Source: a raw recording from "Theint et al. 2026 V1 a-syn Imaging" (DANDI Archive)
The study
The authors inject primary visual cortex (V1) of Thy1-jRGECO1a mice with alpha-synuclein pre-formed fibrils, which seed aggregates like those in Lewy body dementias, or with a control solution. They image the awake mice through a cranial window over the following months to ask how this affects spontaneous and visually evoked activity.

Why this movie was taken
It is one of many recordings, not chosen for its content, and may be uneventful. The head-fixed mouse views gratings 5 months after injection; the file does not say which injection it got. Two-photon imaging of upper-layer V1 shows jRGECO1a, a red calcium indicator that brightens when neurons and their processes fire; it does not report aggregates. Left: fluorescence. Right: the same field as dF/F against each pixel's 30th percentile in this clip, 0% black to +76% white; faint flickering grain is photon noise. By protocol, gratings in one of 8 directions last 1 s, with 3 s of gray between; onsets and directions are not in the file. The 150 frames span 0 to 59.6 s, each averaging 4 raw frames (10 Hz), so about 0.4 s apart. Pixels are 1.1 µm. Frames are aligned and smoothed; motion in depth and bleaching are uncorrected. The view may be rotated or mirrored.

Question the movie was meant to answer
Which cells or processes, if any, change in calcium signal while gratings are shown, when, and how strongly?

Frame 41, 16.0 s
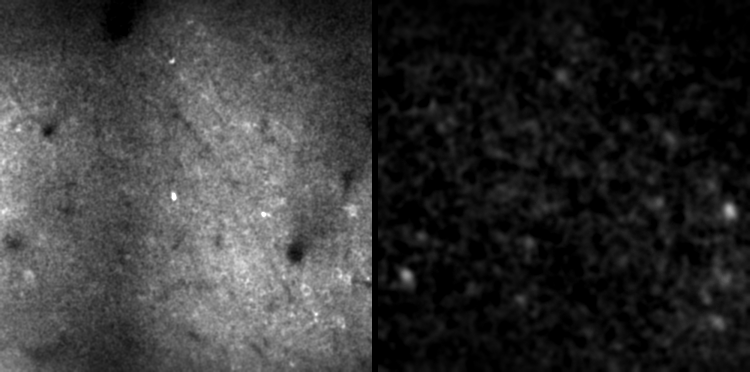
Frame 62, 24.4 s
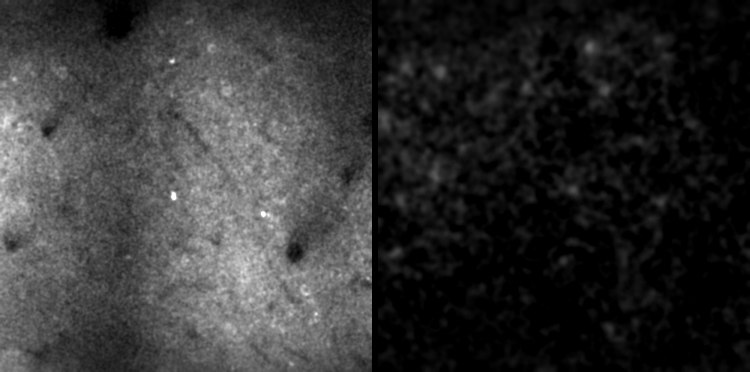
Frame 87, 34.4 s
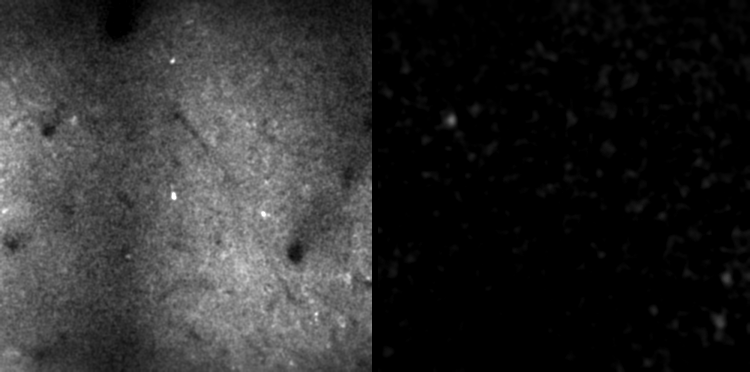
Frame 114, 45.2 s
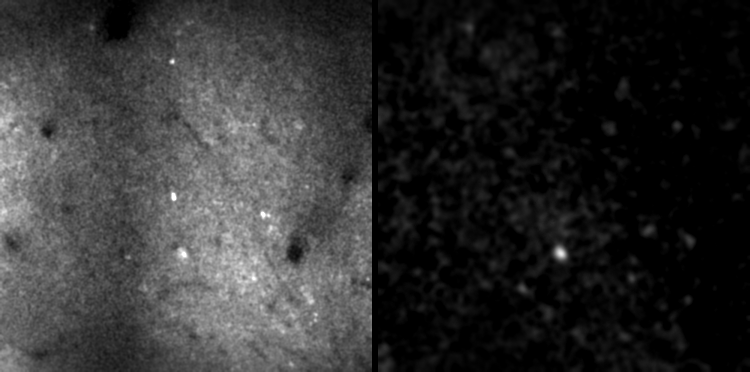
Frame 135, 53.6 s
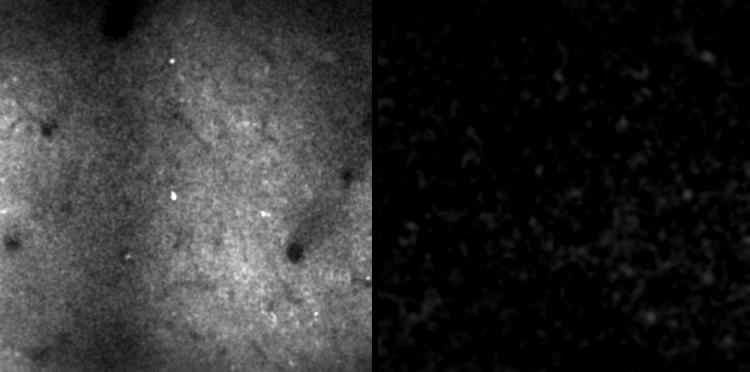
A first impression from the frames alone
Late rises during expected gray mostly follow the same phase of the 16-s sequence. Of the four late rises in the notes (9.2, 25.2, 49.2 and 57.2 s), three follow the 6.8, 22.8 and 54.8 s cycles, which are one set spaced by multiples of 16 s. They come 1.6 s before the left-edge neuron's preferred cycle. One or both of the upper pair are bright at 8.4, 25.2 and 57.6 s, so the late phase may not be as free of repeating cells as the summary says. This could be an orientation-specific off response, rebound or learned anticipation. The near-silence at 41.6 s is an exception, and three of four could be chance.

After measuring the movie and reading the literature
Late brightenings show no detectable tie to sequence
In a one-minute recording of a mouse viewing gratings, the cells answering the gratings repeat every 16 seconds, but the extra brightenings in the gray gaps show no detectable tie to that sequence, although a weak tie limited to one orientation could have been missed.

What cannot be tested comes first. Separating rebound from anticipation or arousal needs stimulus identities, many repeats, a shuffled order, and running and pupil traces. The file has none, and this clip gives 3-4 repeats per 16-s position.

Seen: the field brightens every 4 s, as the protocol predicts, and the order of stimuli repeats. Among 137 local maxima, evoked patterns are more alike 4 or 8 cycles apart than at other spacings (difference 0.34, p<0.0005); 2 of 3 other grating movies agree. Fixed order with opposite directions four cycles apart would explain this, but that is inference.

Also seen: late rises at 9.2, 25.2, 49.2 and 57.2 s, three of them in 36 of 36 tiles of the field, the one at 9.2 s small. Whether they favour one position depends on the cutoff: 4 of 11, 3 of 8, 3 of 6, 2 of 4 or 2 of 3 late peaks fall in the claimed set. Late amplitude is not significantly related to position (p 0.23-0.69), though that test has no positive control.

Cell identity is the better test. With evoked decay removed, late patterns do not repeat with the sequence (p 0.25-0.31), nor in any of 5 other movies; per-cell late tuning is at chance (p 0.51-0.55), while evoked tuning is clear. The upper pair is not a repeating unit: at 8.4 s its upper cell is on the tail of a grating response, at 25.6 s only the lower fires, at 57.6 s mainly the upper.

Several results favour the reader. The lower cell rises in 3 of 4 set cycles (p=0.02, uncorrected); the two highest late amplitudes are 32 s apart (chance 0.066); three of four in this exact class has p=0.041 if unpicked; other6 shows a field-mean class effect (p=0.025, with drift); and two analyses that left evoked decay in gave positive results. Tuning in one class alone would be missed unless about evoked size. So a strong or general tie is unlikely; a weak single-class one stays open.

The best account is ongoing field-wide activity. The same mouse before a black screen has 16 such peaks a minute, and a window of the same width catches 3-11, against 6 late peaks here. Coherent stimulus-independent neuropil fluctuation is known (PMC5519560). Its driver here is untested. In-plane motion is excluded as a cause and depth motion made unlikely by one steady punctum. Delayed orientation-selective reactivation after flashed gratings is published (PMC4537103). The source paper could not be opened.

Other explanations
1) Off/rebound response to one orientation or direction, weaker than the evoked response: 12%. For: items 1-3 and 5 of the evidence against the main reading. Against: no repeat in late patterns; about 2 of 4 by prominence >=10; nearly absent at 41.2 s; peak about 1.5 s after inferred offset is late for a classic off response. Not excluded below about evoked size in one class.
2) Learned anticipation of the next grating: 3%. Against: late pattern vs next evoked pattern mean r=0.05, vs current 0.09; set cycles 0.14, 0.13, -0.01. For: left-edge neuron at 46% at 25.6 s before its response at 27.2 s, 1 event; no comparable rise before 11.6, 43.2 or 58.8 s. Needs omission or shuffled order; not available.
3) Non-specific late bump after every grating: 8%. For: main movie phase 7 exceeds neighbours by 4.2 +/- 2.0%, 10 of 14 cycles. Against: other grating movies -0.3 +/- 1.3, 0.7 +/- 1.5, 0.8 +/- 0.5.
4) Motion, focus, bleaching or processing: 4%. In-plane shift SD about 0.2 px, max 0.4 px, r=0.11 with brightness. The one bright punctum that was mostly unsaturated and steady (CV 0.09) stays at 0.95-1.08 of median at the four rises, against a depth shift. But two brighter puncta are clipped and unusable, and similarity to the mean image falls slightly when the field brightens (r=-0.53; 0.685 at 25.2 s, mean 0.719, SD 0.011), also expected when neurons fire. Depth motion is therefore not fully excluded.

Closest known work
Nearest for the favoured account: PMC5519560 (passages read): stimulus-independent neuropil fluctuations in L2/3 of mouse V1, strong and coherent over at least 200 um. Same: field-wide rises not tied to stimulus identity. Differs: OGB/GCaMP6s, not jRGECO1a, no injection. Nothing is left as new under this account.
Nearest for the reader's account: PMC4537103 (passages read): awake mouse V1, flashed gratings cause long-delayed orientation-selective reactivation lasting about 2 s, also by two-photon imaging. Differs: late LFP activity not evident for flashes over 200 ms; gratings here last 1 s, and no selectivity is detected. A late response after a 1-s drifting grating would be the new part.
PMC10849505 (passages read): L2/3 sequence learning; activity at omitted elements and gray-interval ramping already present at baseline. Differs: trained sequence, omissions, ramp up to the end of the gray period.
PMC5883328 (search opening only): arousal modulates V1 potential; supports only the plausibility of arousal.
PMC8643497 (search opening only): cortical dysfunction in a synuclein model; no late responses in what was seen.

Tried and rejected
Running-mean subtraction suggested late repetition; rejected because it carries evoked pattern into late frames. Eta-squared of late rise minus mid level (p=0.03); decay removed and retested, p=0.51-0.55. First static-spot control used wrong positions; redone with puncta found from the 10th-percentile image. My first version of this report called the late rises unrelated to the sequence; narrowed to no tie detected, because one-class power is poor. Processing as a cause: measurements used the left panel with display gamma undone, so the 30th-percentile dF/F baseline cannot create the rises; 4-frame averaging (0.4 s) blurs timing, and the excerpt (600 of 1500 raw frames) leaves only 3-4 repeats per 16-s position and 1-2 per 32-s position, which is how chance can look like tuning.

